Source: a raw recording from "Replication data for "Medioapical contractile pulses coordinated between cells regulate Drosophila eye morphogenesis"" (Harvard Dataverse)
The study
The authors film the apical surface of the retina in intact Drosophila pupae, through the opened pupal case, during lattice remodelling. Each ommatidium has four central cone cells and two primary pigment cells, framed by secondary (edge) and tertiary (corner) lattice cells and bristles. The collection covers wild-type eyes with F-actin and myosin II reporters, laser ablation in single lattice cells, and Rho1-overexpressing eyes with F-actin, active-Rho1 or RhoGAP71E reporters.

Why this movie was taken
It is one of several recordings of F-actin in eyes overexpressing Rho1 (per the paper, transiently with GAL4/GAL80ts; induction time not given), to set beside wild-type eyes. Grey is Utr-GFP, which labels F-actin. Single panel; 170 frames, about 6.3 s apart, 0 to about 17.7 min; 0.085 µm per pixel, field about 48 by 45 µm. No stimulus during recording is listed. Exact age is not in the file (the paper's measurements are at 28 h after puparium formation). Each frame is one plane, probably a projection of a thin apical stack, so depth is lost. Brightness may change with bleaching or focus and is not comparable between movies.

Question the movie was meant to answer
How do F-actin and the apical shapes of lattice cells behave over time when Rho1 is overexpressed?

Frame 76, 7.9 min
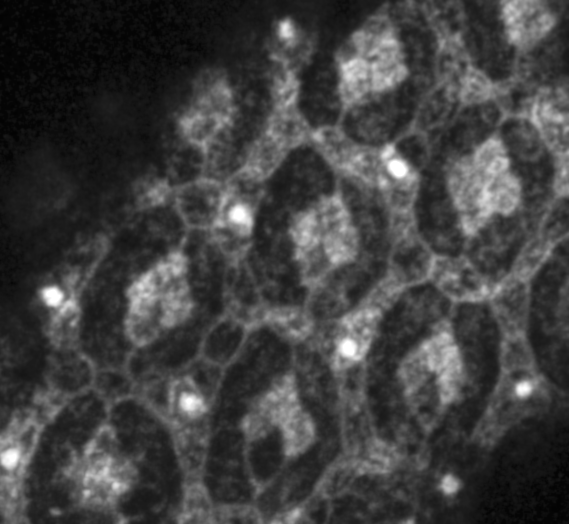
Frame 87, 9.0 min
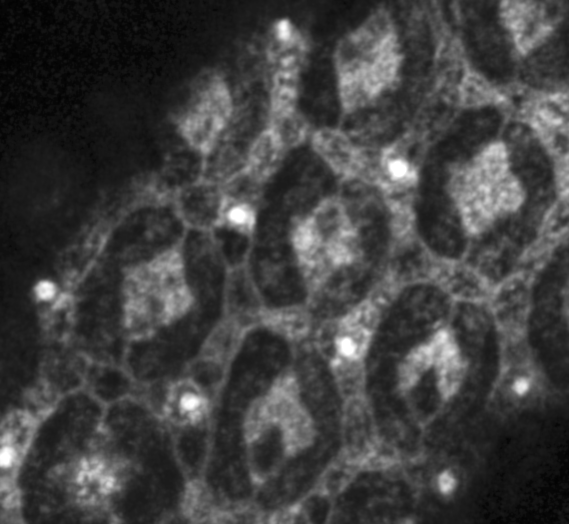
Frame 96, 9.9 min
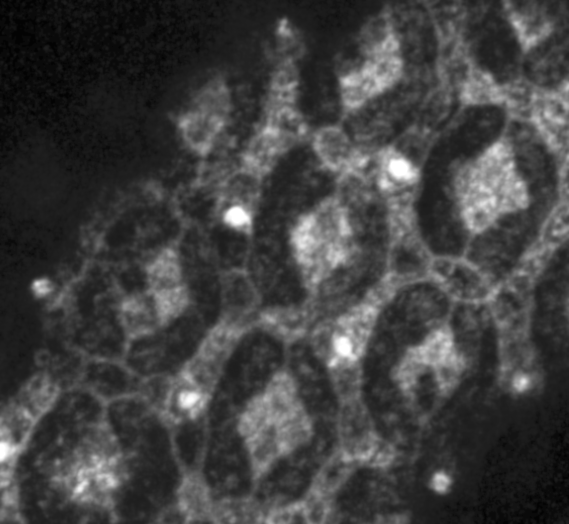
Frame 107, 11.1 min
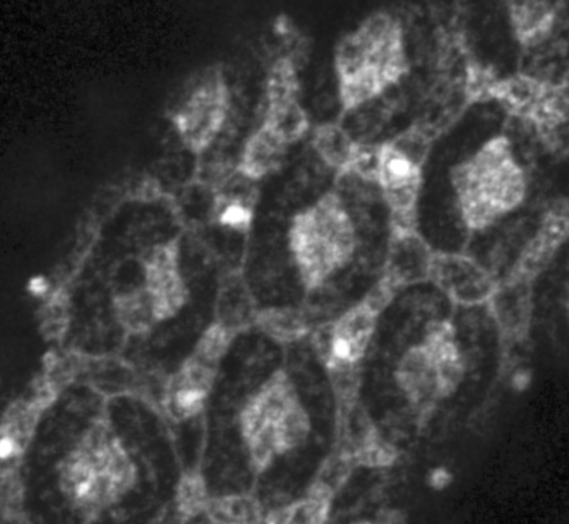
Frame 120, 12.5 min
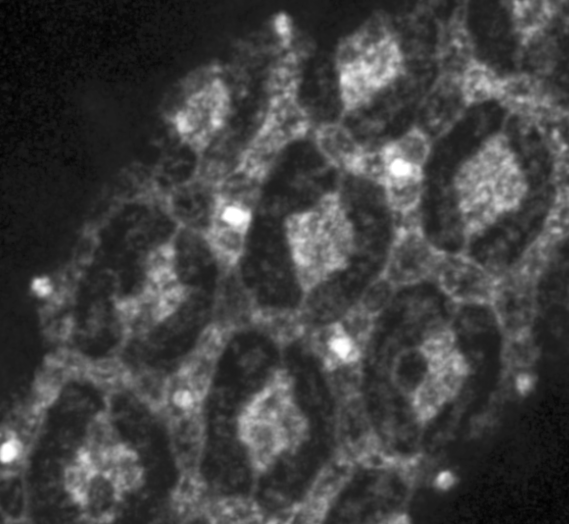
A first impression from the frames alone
A very dark apex contains a smaller actin ring, which shrinks and leaves a bright actin focus. From about 8.4 min this apex is at least as dark as the primary cells. Near 9.5-9.9 min a small faint ring appears inside it. By 11.6 min there is one crisp ring around a dark centre, which shrinks at 12.0-12.5 min, and by 13.1 min a bright spot marks about the same place in an actin-rich strip. The earlier filling of this cell (1.9-3.0 min) occurred across the apex without such a ring. Blebs in other cells are known to rebuild an actin cortex and retract. Inference: recovery here may be retraction of an apical bulge, purse-string closure of the apex, or macropinocytic-like internalisation. A cell edge tilting through the imaged slice could also mimic a nested ring.

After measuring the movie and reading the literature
Bare cell surface refills with actin edge-first
In a fly eye with extra Rho1, one cell's surface loses its actin signal for about three minutes and then refills from its edges inward, so that the last dark patch looks like a shrinking ring.

What could not be tested comes first: there is no depth, membrane or myosin signal, and the source paper could not be read. Bulging, retraction and contraction are therefore inference.

In this Rho1-overexpressing eye, one lattice cell under the central ommatidium's marginward bristle alternates between actin-rich and actin-poor. It is dark at the start, full by 3-4 min, dark again from 8.4 to 11 min and very bright by 13 min.

The first reader joined three things. A faint ring about 1.3 um across appears inside the dark apex, best at 9.1-9.5 min; its score is only modestly above earlier frames. It is then absent for some 50 s while the apex is plainly dark. The crisper ring from 11.5 min is the border of the remaining bare area, which falls from 1.8 to 0.8 um across by 12.4 min. The final bright focus lies about 1 um from the last hole and is bright before the hole closes, so it is not the collapsed ring.

Refilling is edge-first: centre pixels lag by 57 s (rho 0.78), the most ordered of 24 refills here. The same cell's earlier refill has the same sense, and which is more ordered depends on the threshold used.

It is not the rule. Strong ordering occurs in 6 of 24 refills here and 13 of 34 in Rho1 Eye 1, against 2 of 17 and 0 of 21 in wild type. The main movie's median matches one wild-type eye, wild-type refills are weaker, and amplitude was not matched, so a Rho1 effect is not established. Of four other high-scoring Rho1 sites enlarged, three showed a closing rim or edge-first fill and one filled patchily.

Could processing make it? Each frame is probably a projection of a thin stack, so an apex leaving and re-entering it could mimic loss and edge-first return; nearby cone and primary boxes dimmed and sharpness rose meanwhile. My smoothing blurs but does not by itself create a centre lag at per-pixel half-rise; moving junctions can add some. The two rings were joined by viewing excerpted frames.

Best reading (about 65%): medial actin loss, then return from the junctions inward. The nearest paper opened, on fly abdominal cells, already reports Rho1-driven cycling between junctional and apicomedial actin, blebbing, and focus assembly from the periphery. Left as new is only the closing bare patch in this retina: a case of a known kind, of modest interest.

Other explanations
Local depth or tilt change: about 15% as the whole cause, 30% as a contributor. Not excludable without z. For it: the adjacent cone-cell box fell from 107 (frame 96) to 77 (126), the left primary box from 76 to 56-63, and local sharpness rose from 3.7 to 4.7 through the refill (boxes are unregistered, and the sharpness box includes the target cell). Against: right primary cell and whole frame nearly flat, no duplicate frames, the only jump at frames 42-43.
Purse-string closure: about 10%. A bounded hole shrinks, but actin fills behind it as a sheet rather than a distinct travelling rim; myosin untested.
Macropinocytic-like internalisation: about 5%. No cup closure or inward-moving vesicle seen; focus about 1 um from the hole.
Own junction or a second cell as the ring: about 5%. By eye filled actin separates hole and lower junction at frames 113-121, but the right and upper sides do coincide with junction and bristle.
Timing bias: per-pixel half-rise gives no lag for a synchronous rise, but moving junctions add lag, so 57 s is an upper estimate.

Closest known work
Nearest opened: PMC7132776 (abstract and passages), fly abdominal larval epithelial cells. Same: raised Rho1 makes cells cycle between a junctional cortical and an apicomedial actin network; active Rho1/Rok gives apical cortical blebbing; focus assembly begins at the periphery of the apicomedial network. Differs: tissue; active Rho1 there abolished rhythmic activity; passages read describe no closing bare patch. Left as new: only the closing bare patch in this retina.
PMC4110400 (passages opened): expanding blebs lack F-actin and rebuild a cortex before retracting; cultured cells.
PMC4632591 (passages opened): bleb model; growth 10-30 s, retraction 1-2 min; not an epithelium.
PMC2064701: could not be opened, not used.
PMC7403717, PMC5865161: search openings only, background.

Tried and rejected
Rejected: one continuous ring; ring collapsing into the focus; earlier fill as different in kind; Rho1-specific ordering as established (medians overlap, amplitude unmatched).
Discarded measurements: late radial fit, hit its radius limit; hole segmentation at frame 117 and from 120, leaked.
Results against or neutral: Eye 1 site with rho 0.63 fills patchily; a very dark cone-cell hole in Eye 1 never refills within the movie; time-reversed (loss) events have medians 0.09 and 0.15 in Rho1 but 0.18 and 0.28 in wild type, with rho > 0.4 in 3 of 22, 2 of 27, 4 of 18 and 1 of 6, so the metric's baseline is above zero and wild-type Eye 2 losses are more ordered than its gains (0.14); neighbouring boxes were not steady.
Not run: null for the faint ring, amplitude-matched comparison, optical flow.

